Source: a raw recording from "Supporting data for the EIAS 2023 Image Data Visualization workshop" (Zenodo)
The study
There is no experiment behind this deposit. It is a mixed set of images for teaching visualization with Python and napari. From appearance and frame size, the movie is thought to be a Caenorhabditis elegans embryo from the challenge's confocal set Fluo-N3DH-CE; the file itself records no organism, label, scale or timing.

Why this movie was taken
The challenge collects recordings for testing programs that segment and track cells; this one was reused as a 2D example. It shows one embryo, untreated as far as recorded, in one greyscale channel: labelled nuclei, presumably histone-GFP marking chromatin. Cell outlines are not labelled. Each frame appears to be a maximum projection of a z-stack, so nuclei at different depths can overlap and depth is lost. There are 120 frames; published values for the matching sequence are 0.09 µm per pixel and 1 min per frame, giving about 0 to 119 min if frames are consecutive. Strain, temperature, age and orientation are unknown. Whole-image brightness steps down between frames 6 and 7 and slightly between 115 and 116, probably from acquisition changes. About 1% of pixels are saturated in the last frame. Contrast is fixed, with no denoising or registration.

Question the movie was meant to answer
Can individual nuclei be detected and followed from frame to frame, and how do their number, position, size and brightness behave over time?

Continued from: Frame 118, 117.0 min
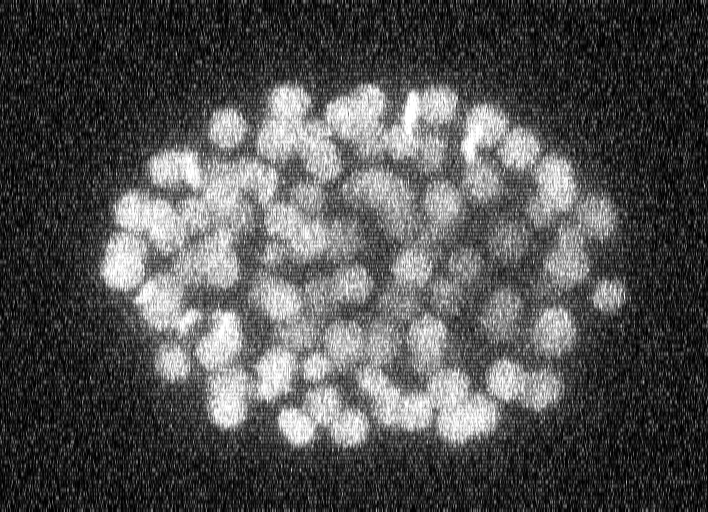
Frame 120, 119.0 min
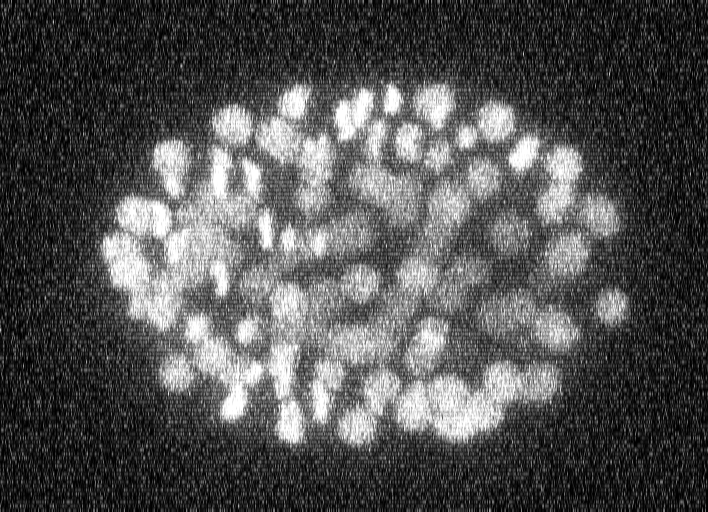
The AB-like cells now enter mitosis in numbers, so the leading divisions seen at 117 min have become a broad but loosely timed wave, concentrated anteriorly and dorsally. The foremost of the two dorsal plates seen at 117 has split by 118, its sets about 3 µm apart along the long axis, as its plate predicted. A central cell forms an oblique plate at 118 min and holds two chromatin sets about 3 µm apart at 119, separating along the same axis. An anterior-ventral plate at 118 is replaced by two compact masses about 4.5 µm apart, though small nuclei overlapping there make that pairing less certain. The paired dorsal plates at 119 replace adjacent round nuclei, so they are probably neighbouring cells at metaphase rather than sister sets. The anterior haze fits soluble label escaping as envelopes break down.

Many posterior and ventral nuclei stay round, as do the dim interior nuclei, including presumed E-lineage cells. Shared ancestry probably still groups AB divisions, while E keeps its slower clock. The recording ends mid-wave; 128 AB cells would be expected only if all complete it.

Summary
This probable C. elegans embryo divides a fixed volume into ever smaller cells while each lineage runs its own cell cycle. Four interphase nuclei at 0 min become eight by 15 min, with ABa and ABp dividing first, then EMS, then P2. In other work, PAR polarity sets this order.

AB waves follow near 17–20, 34–39, 56–61 and 81–91 min, and a sixth is under way at 119. The AB cycle lengthens from about 15 to over 30 min and each wave loosens. AB nuclei shrink from about 7 to under 4 µm at half-maximum brightness, probably as smaller cells supply less material to import.

The presumed E cells, born by 27 min, stay in interphase while drifting inward, consistent with early gastrulation. They divide about 3 min apart: the anterior one breaks down at 58 min and probably splits by 61, and the posterior one splits at 63–64. Cycles of 35–38 min approach the 40–42 min known for Ea and Ep [PMC4152275]. Interior divisions at 67–71 min fit MS, 22–25 min after its daughters divided. Four nearby central divisions at 102–111 min suggest E going from four cells to eight. From about 65 min, scattered internal and posterior cells divide between AB waves.

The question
Partly. Through 15 min every nucleus can be detected and its parentage read, and most can still be followed to about 44 min (roughly 24 cells). By 59, and especially 88–119 min, projected overlap makes counts estimates (about 45, then approaching 90) and identities inferences. Interior mitoses, such as the anterior E division at 58–61 min and the thin streaks at 96, are easily hidden by brighter neighbours.

Nuclei multiply in lineage-specific waves, become smaller, and repack by 1–4 µm. Each dims or condenses at mitosis and refills afterward. AB nuclei brighten late, but acquisition steps, overlap and saturation prevent a quantitative reading. Following nuclei through the later waves would need the original z-stack.

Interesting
First, much of the label behaves as soluble nuclear protein: nuclei dim and cytoplasm brightens at 2 min and again at 17 and 34 min. This could report envelope breakdown and re-import. Confidence is fairly high; an envelope marker and photobleaching would test it.

Second, presumed E nuclei are larger and dimmer than AB nuclei at 88 and 105 min. Similar amounts of histone diluted in a larger nucleus could explain this, as could lineage differences in import or light loss with depth. The contrast is clear but its cause is uncertain. Integrated intensity per nucleus in depth-corrected stacks, beside a DNA dye, would separate these.

Third, between 91 and 96 min peripheral nuclei shift in one circumferential sense while several deep nuclei barely move. This could be active cell rearrangement or partly rolling inside the eggshell. Confidence is low; three-dimensional tracking with a membrane marker, then myosin inhibition, would distinguish them.

